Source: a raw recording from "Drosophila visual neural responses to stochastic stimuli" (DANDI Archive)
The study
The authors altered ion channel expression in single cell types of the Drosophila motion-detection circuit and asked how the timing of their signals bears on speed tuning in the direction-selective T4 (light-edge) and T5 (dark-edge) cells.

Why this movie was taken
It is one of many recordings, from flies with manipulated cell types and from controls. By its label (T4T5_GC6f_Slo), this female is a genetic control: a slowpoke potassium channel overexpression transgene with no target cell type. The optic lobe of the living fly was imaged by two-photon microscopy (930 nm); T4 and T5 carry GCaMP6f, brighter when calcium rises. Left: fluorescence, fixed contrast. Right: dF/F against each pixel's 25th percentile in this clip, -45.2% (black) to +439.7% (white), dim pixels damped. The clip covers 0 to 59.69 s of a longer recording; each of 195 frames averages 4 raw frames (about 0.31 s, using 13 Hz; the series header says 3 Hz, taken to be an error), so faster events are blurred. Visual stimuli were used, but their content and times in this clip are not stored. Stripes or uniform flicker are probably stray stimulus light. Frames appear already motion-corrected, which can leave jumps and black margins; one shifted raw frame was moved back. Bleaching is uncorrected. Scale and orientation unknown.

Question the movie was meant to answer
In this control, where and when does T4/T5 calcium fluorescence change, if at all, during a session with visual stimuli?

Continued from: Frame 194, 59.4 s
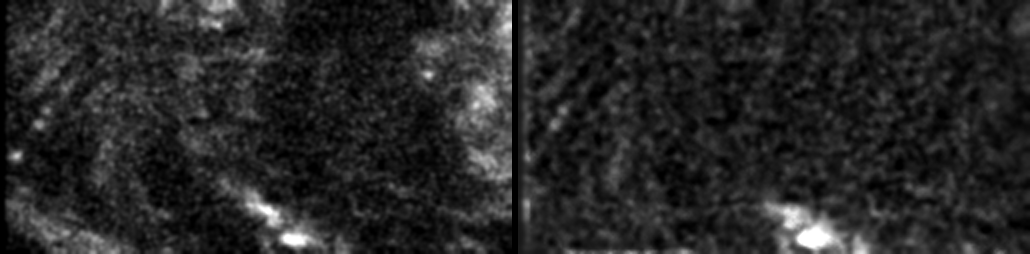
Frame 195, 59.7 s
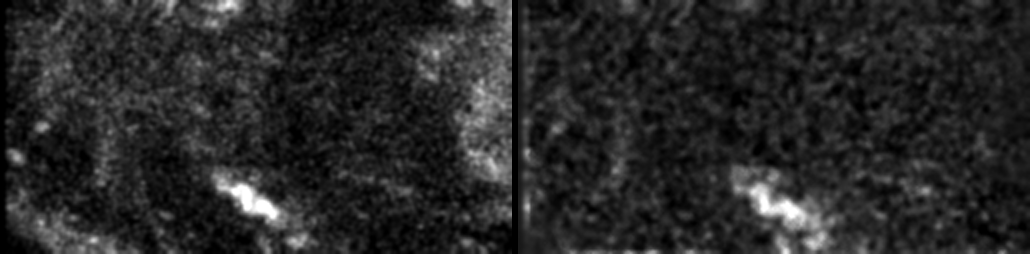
The high GCaMP6f signal shifts along the diagonal T4/T5 strand, away from the field border, within one sample. The border bead dims sharply to a small remnant in place, while the strand's next stretch becomes a zigzag of thick beads at the top of the dF/F scale, with a fainter patch beyond. Neighbouring neurites depolarising in turn, with calcium clearing from the first as it enters the next, would fit.

The edge spots and lobed region stay roughly in place, so a simple sideways shift of the tissue is unlikely. The bead, strand and fainter patch repeat the order seen at 11.1 to 11.7 s, 48 s or two background cycles earlier, which makes chance focal drift a poor explanation. The zigzag form may still come from averaging displaced raw frames.

The clip ends before this signal decays. Across it, the strong changes are local, last from under a second to several seconds, and mostly fall while the background glow is rising or falling, with some at its low level. The lobed region never shows a clear broad rise. Stimulus content is still unknown, so direction preference and T4 or T5 identity cannot be assigned.

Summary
T4 and T5 neurons compare light- or dark-edge signals from neighbouring columns. From other work, their axons carry direction-selective responses to four lobula plate layers in a retinotopic map (PMC5582866); depolarisation opens calcium channels, and GCaMP6f reports the calcium. Here T4/T5 processes gave brief, local rises in five main bouts: about 7.4 to 12 s (a neurite patch, then a bead and strand in the diagonal band), 23.1 to 29.5 s (the band, a cluster, then the dark gap), 31 to 36 s (gap and long bent bundle, then a signal travelling along the band to a border bead), 45.5 to 50 s (a diffuse group, then a stationary spot) and 55 s to the end (gap, bent process, upper group, then bead and strand). A nearly uniform background glow, probably stray stimulus light, rose from about 7.4, 31 and 55.5 s and fell from about 20.5 and 44.5 s. Activity concentrated around these changes, and bright plateaus were mostly quiet. Movement sharpened, doubled and blurred neurites, but did not track the bouts. The lobed region never showed a clear broad rise, although single lobes brightened near 24.6 and 48 to 51 s.

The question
The movie answers where and when well, and what drove it only in part. GCaMP6f changes mainly in thin processes, the diagonal band and the dark gap. Responses recur with the background cycle of about 24 s: the gap and bent process near 31.4 and 55.4 s, and the border bead at 11.1, 35.4 and 59.1 s. Another control fly shows similar structures lighting up at nearly the same times, and two more controls share the background cycle with less similar response times. Most strong episodes are therefore probably calcium responses to the display, brightening for some and darkening for others. The weak strands at 14.5 to 16.3 s fall on the bright plateau during large displacements and remain doubtful. Stimulus content, direction and T4 or T5 identity are not recorded, and control clips alone cannot show whether overexpression in a target cell type alters responses.

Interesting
1. The gap patch precedes the bent process twice, 24 s apart, in step with a brightening background and with another fly. The same neurites are probably recruited in order by a repeated stimulus. Confidence is fairly high that it is stimulus-driven, low on what the stimulus was. Aligning the recording to the stimulus file would settle it.

2. Activity travels along the diagonal band in opposite orders: border bead then strand at 11.1 to 11.7 and 59.1 to 59.7 s, strand then bead at 34.8 to 35.4 s. This may be a retinotopic sweep by edges moving in opposite directions, or different neurite layers crossing the plane. Confidence is moderate. Single bars moved both ways, with volumetric imaging, would test it.

3. The lobed region stays nearly flat while thin processes flare, yet single lobes rise by nearly half around the two darkening periods. It may be weakly driven tissue, a bright baseline hiding responses, or local focal change. I am confident of the contrast, not its cause. A calcium-insensitive red marker and anatomical registration would distinguish these.

